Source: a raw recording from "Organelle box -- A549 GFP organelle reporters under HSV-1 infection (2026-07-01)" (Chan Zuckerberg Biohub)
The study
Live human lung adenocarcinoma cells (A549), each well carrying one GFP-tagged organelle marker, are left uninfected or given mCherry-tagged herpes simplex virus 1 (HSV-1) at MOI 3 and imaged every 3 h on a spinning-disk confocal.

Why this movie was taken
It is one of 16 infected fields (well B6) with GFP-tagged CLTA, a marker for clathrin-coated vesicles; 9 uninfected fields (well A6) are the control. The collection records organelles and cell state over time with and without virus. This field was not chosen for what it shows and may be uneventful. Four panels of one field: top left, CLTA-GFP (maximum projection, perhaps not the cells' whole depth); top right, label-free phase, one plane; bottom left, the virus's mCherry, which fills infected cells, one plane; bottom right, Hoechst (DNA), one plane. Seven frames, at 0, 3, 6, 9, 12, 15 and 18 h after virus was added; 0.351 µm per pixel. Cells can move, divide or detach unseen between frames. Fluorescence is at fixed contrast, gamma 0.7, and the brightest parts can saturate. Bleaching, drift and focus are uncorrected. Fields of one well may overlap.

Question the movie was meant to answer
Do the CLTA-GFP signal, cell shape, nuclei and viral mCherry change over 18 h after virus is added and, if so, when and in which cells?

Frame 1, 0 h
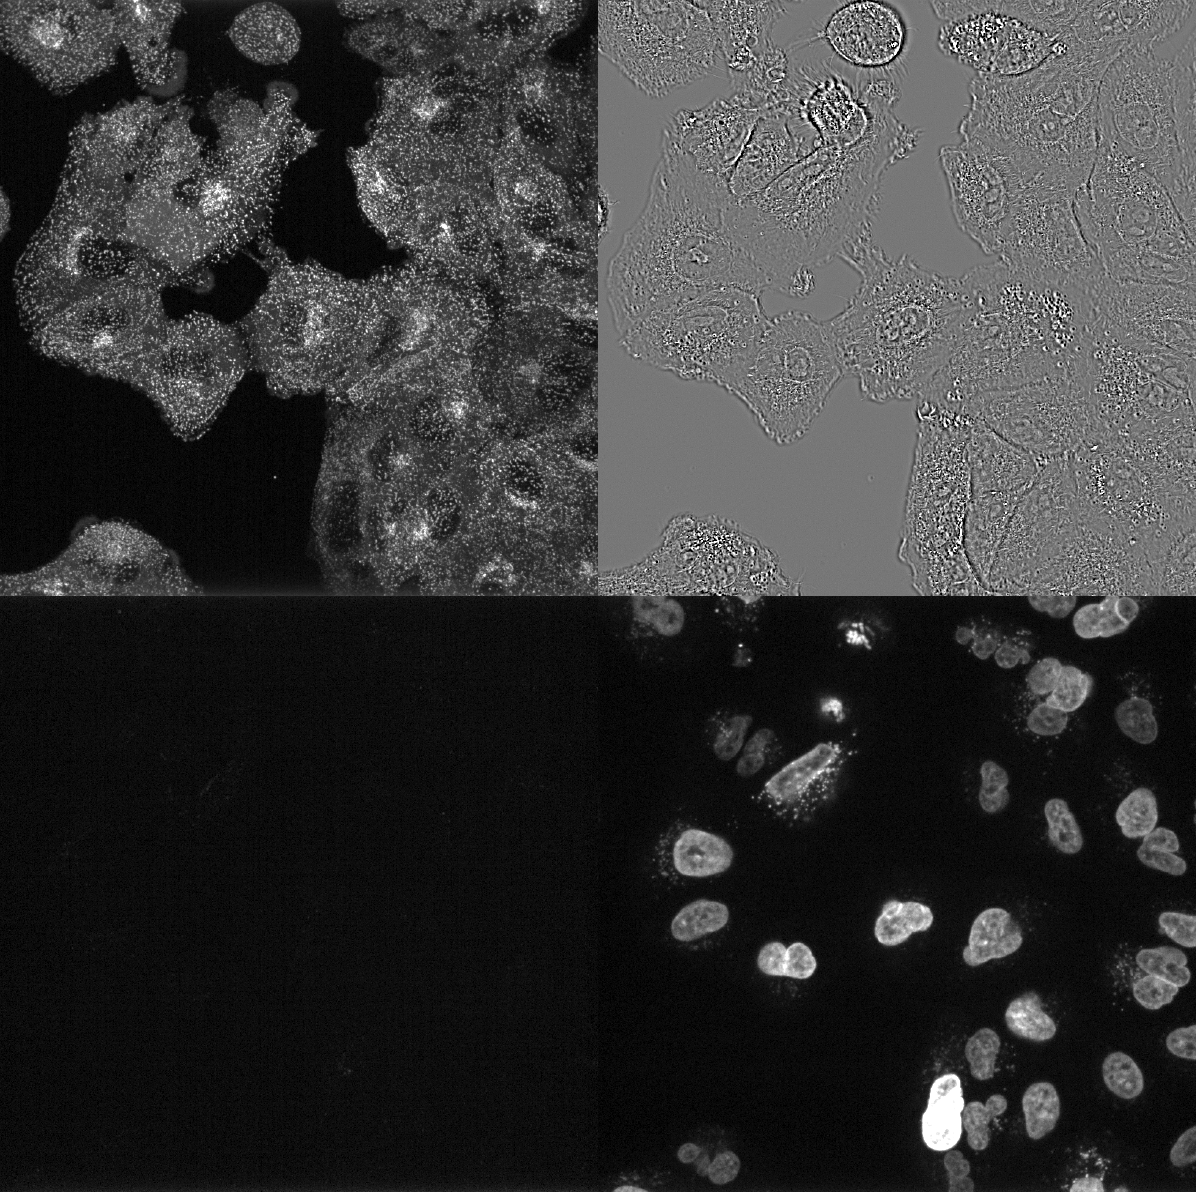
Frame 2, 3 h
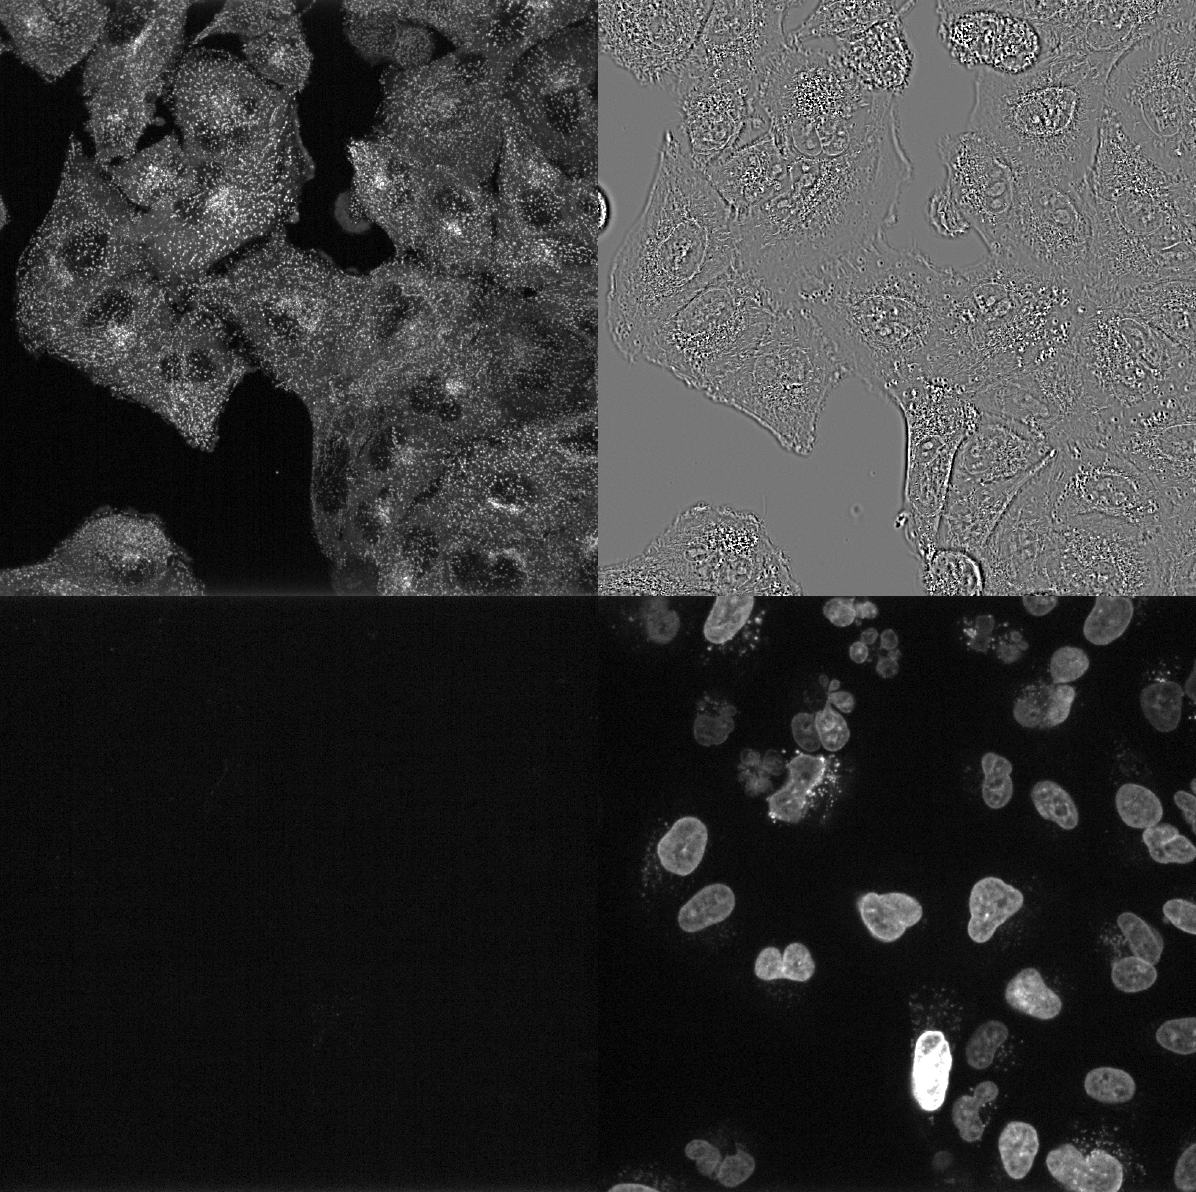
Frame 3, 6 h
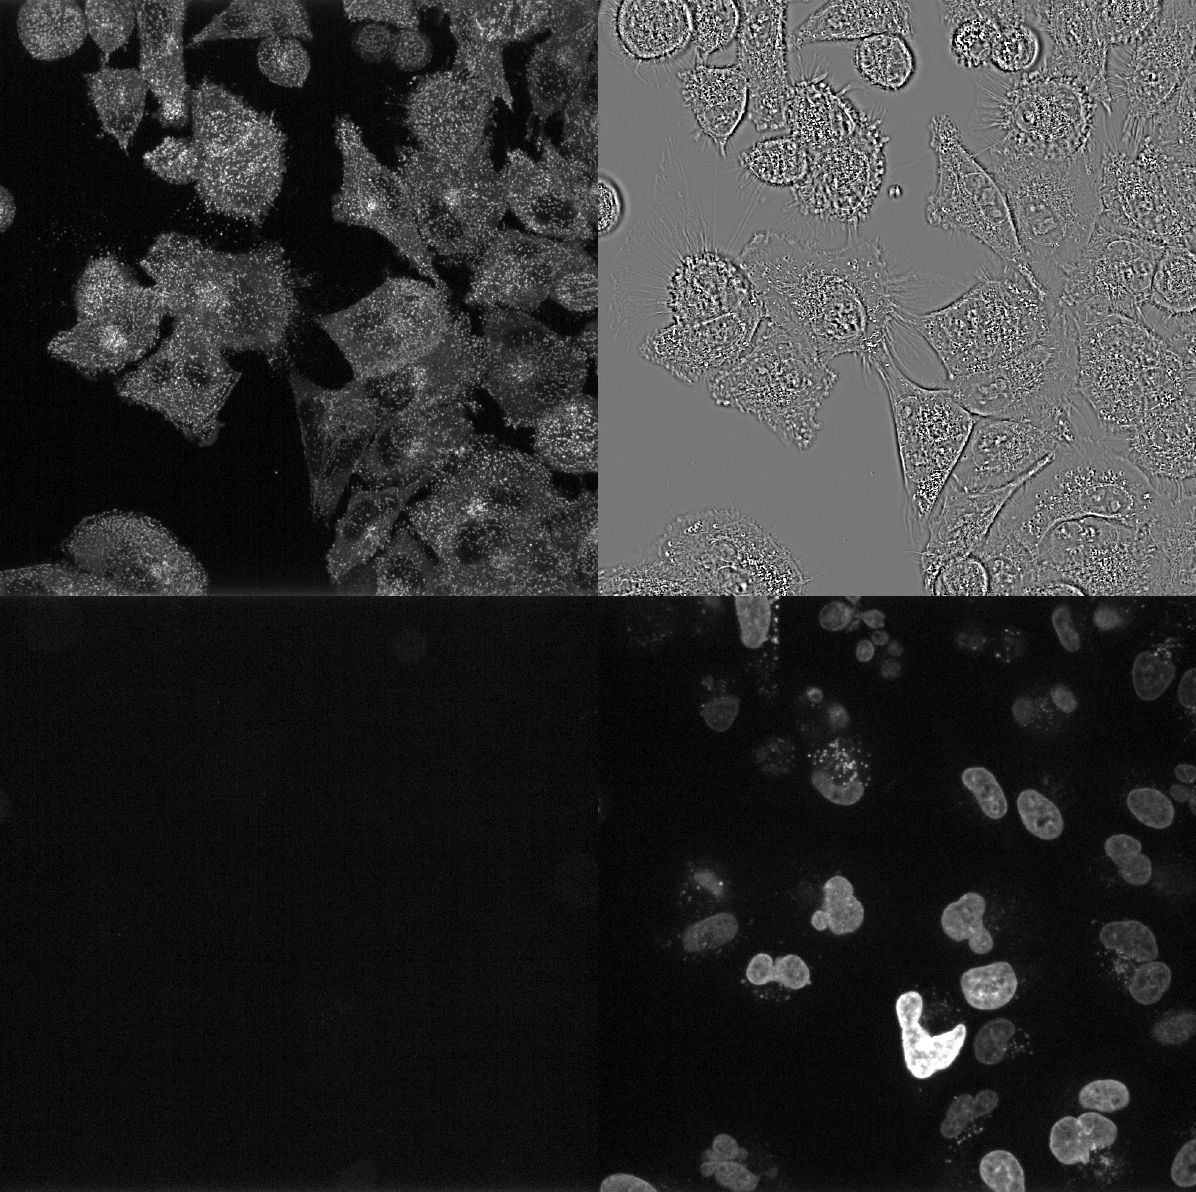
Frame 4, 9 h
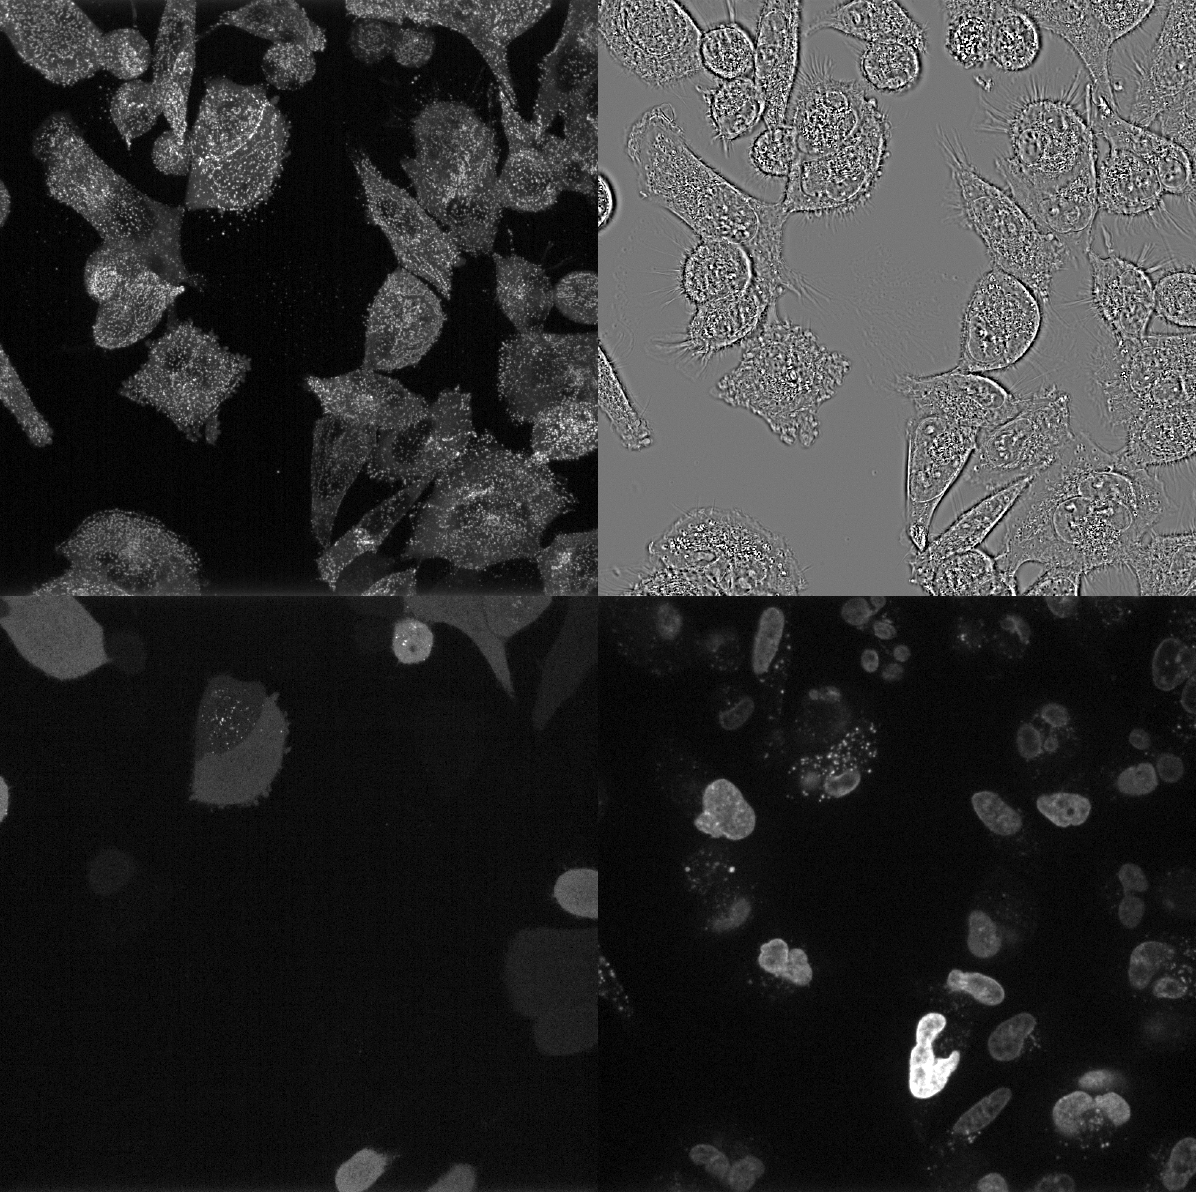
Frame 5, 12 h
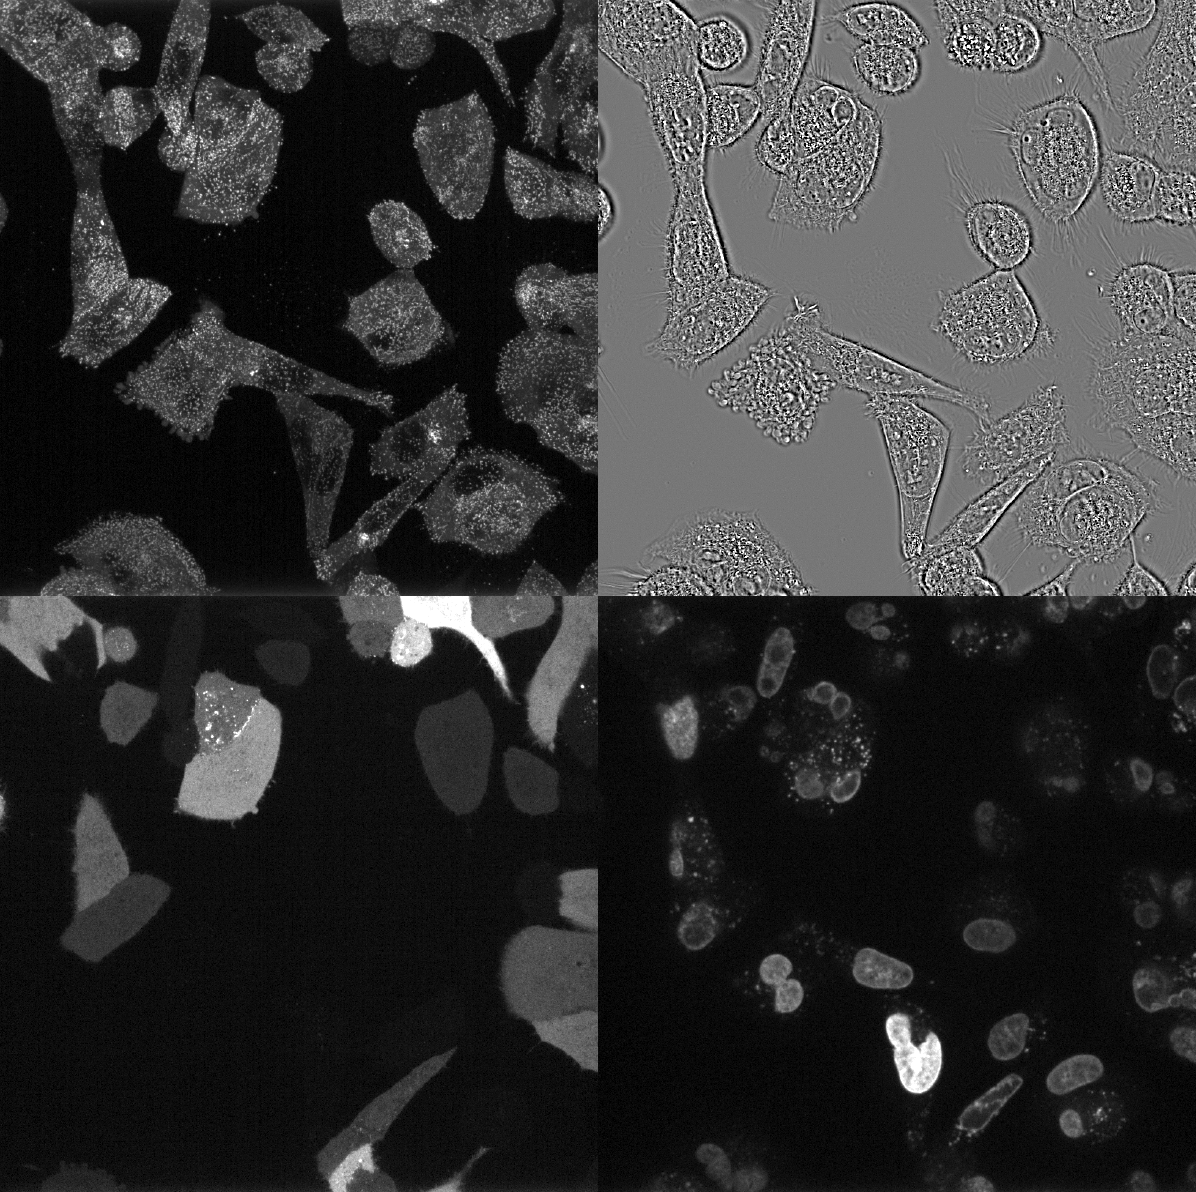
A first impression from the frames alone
Sheet contracts together before most cells make detectable viral reporter. Frames: most cells are still spread and joined at 3 h. By 6 h many have contracted and separated, when mCherry is at most barely above background in a few cells. At 9 h only a minority are positive, yet many negative cells have contracted. The notes record uninfected sheets closing over the same hours. Inference: contraction is more synchronous than reporter onset, so it may come from incoming virions, an early viral protein, a signal released by infected neighbours or something in the inoculum, rather than from late expression. A slow-maturing reporter could explain part of the lag.

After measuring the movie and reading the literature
Herpes-infected cells draw in before reporter shows
In three fields of one herpes-infected well, lung cells pulled in and separated about 3.5 to 4 hours before the virus's red marker became measurable over half the cell area, while cells in a virus-free well kept spreading; they did not all draw in together, and what triggers it was not tested.

The tests that would decide the cause, inactivated virus, virus-free inoculum, a second infected well and ICP4 or ICP0 staining, cannot be run on these movies. What follows is timing only, from three fields of one infected well and three of one control well.

A549 cells exposed to HSV-1 let go of each other and draw in, in 3 of 3 infected fields and 0 of 3 uninfected ones. Cover in the main field rises from 0.70 to 0.757 by 3 h, then falls to 0.586 at 6 h and 0.50 at 9 h, while uninfected fields climb to 0.92-0.97. Thresholds and phase agree, so this is not a processing effect.

The first reader's order of events holds. At 6 h, 65 of 71 scorable infected cells are below the mCherry floor. Of these 65, 42 already have the high-contrast phase look of drawn-in cells, but only 20 are also small; at 9 h the figures are 32 and 23 of 39. Half-loss of cover leads half-maximal mCherry area by 3.5-3.8 h in all three fields. The lag is a population estimate: GFP is a projection and mCherry one confocal plane, so thin or out-of-plane cells may be called negative too long, and the threshold matters.

The word 'together' does not hold. Contraction is spread over 5.0, 4.2 and 3.4 h against 4.0, 4.2 and 4.7 h for mCherry, narrower in only one field, and a spread negative cell remains at 12 h.

The likeliest cause, inferred, is ordinary cytopathic effect beginning cell by cell before the reporter can be seen. Texture goes with mCherry at 6 h in 3 of 3 fields, but near the noise floor and possibly through cell thickness; at 9 h the relation reverses in one field, and shape at 6 h predicts turning positive only as a trend (p about 0.08). The promoter is unknown. Virion proteins, neighbour signals, inoculum and well differences stay open; infected fields had slightly more phase texture even at 0 h.

The nearest work, a dual-reporter virus, already places stress-fibre change before the late gC signal and rounding as gC appears. A mutant with poor late translation that does not round fibroblasts warns against assuming an early cause. What is left as new is the size of the lag here.

Two main-field cells stay dark to 18 h, but their areas do not show them clearly contracted, and a third dark cell has an infected-looking nucleus. A dark cell is therefore not shown to be an uninfected one.

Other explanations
1. Incoming virion proteins, no viral gene expression needed: about 0.12. For: contraction precedes reporter; B_6_14 falls 0.63 to 0.561 by 3 h. Against: 2 of 3 fields still gain cover from 0 to 3 h, and the loss is spread over hours. Untested.
2. Signal from infected neighbours: about 0.08. For: drawn-in cells without reporter. Against: contraction starts when almost no cell is positive; a spread negative persists at 12 h. Neighbour distance was not tested.
3. Inoculum, handling or well difference: about 0.1. For: one well each, no mock inoculum described; infected fields already had more phase texture at 0 h (0.057-0.085 vs 0.040-0.047). Against: deepens over hours without recovery.
4. Mechanical pulling apart by contracting neighbours: may contribute; cannot be excluded with 3 h steps.
5. Imaging or processing: contraction itself about 0.02, since GFP area at three thresholds and phase agree and controls, processed alike, gain area. The size of the lag is less safe: GFP is a projection and mCherry one confocal plane, so thin spread cells or cells out of plane may be called negative late, and area weighting and the threshold shift the half-times. This could lengthen the lag; it is unlikely to create it all.

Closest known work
Nearest: PMC7948757 (opened in passages), dual-reporter HSV-1 (eYFP-ICP0, gC-mCherry). Same: stress-fibre changes seem to begin in stage 2, before gC-mCherry; cells usually start to round in stage 3, as gC appears; strong cell-to-cell variation. Differs: staged by early and late viral proteins, not timed cover area. What is left as new is only the number: a 3.5-3.8 h population lead over an mCherry of unstated promoter, in one well of A549.
PMC5671993 (passages): mCherry onset from a CMV promoter at MOI 5 in Vero mostly 100-300 min, spread over 3 h. Same: scattered onset. Differs: earlier, no contraction timing in passages read.
PMC6249643 (passages): live HSV-1-GFP, MOI 10, HeLa, CPE from 8-10 h. Differs: later, no lag to reporter found.
PMC10317221 (passages): a VP22-null virus with poor late translation replicates in fibroblasts without rounding. Speaks against assuming an early cause; other cells, mutant.
PMC5215335 (passages): pUL7-pUL51 stabilises focal adhesions; mutants round faster. No reporter lag.
PMC5676043, PMC10374626 (passages): cell-to-cell variation in HSV-1 expression, A549 included in the latter; no such lag in passages read.
PMC8310316 (passages): in plaques the reporter zone is wider than the chromatin-condensation zone; other endpoint.

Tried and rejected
Synchrony: narrower than mCherry in 1 of 3 fields. Whole-frame artefact: rejected by three thresholds, phase and controls. 0 h mCherry specks as virions: sparse and granular, cannot be told from autofluorescence. Shape predicting reporter: trend at 6 h only, p about 0.08; none for texture at 9 h. Cross-sectional texture correlation: positive in 3 of 3 at 6 h, reversed in B_6_14 at 9 h. 'Fully contracted dark cells' A and B: weakened by their areas. Nuclear rim/centre ratio: failed on cell C (wrong segmentation), so only the picture is used. Cell outlines are nucleus-seeded and approximate in joined sheets; links 3 h apart are uncertain. Control mCherry background was read for A_6_4 (0-1% above 3); the printout for the other controls was cut off.

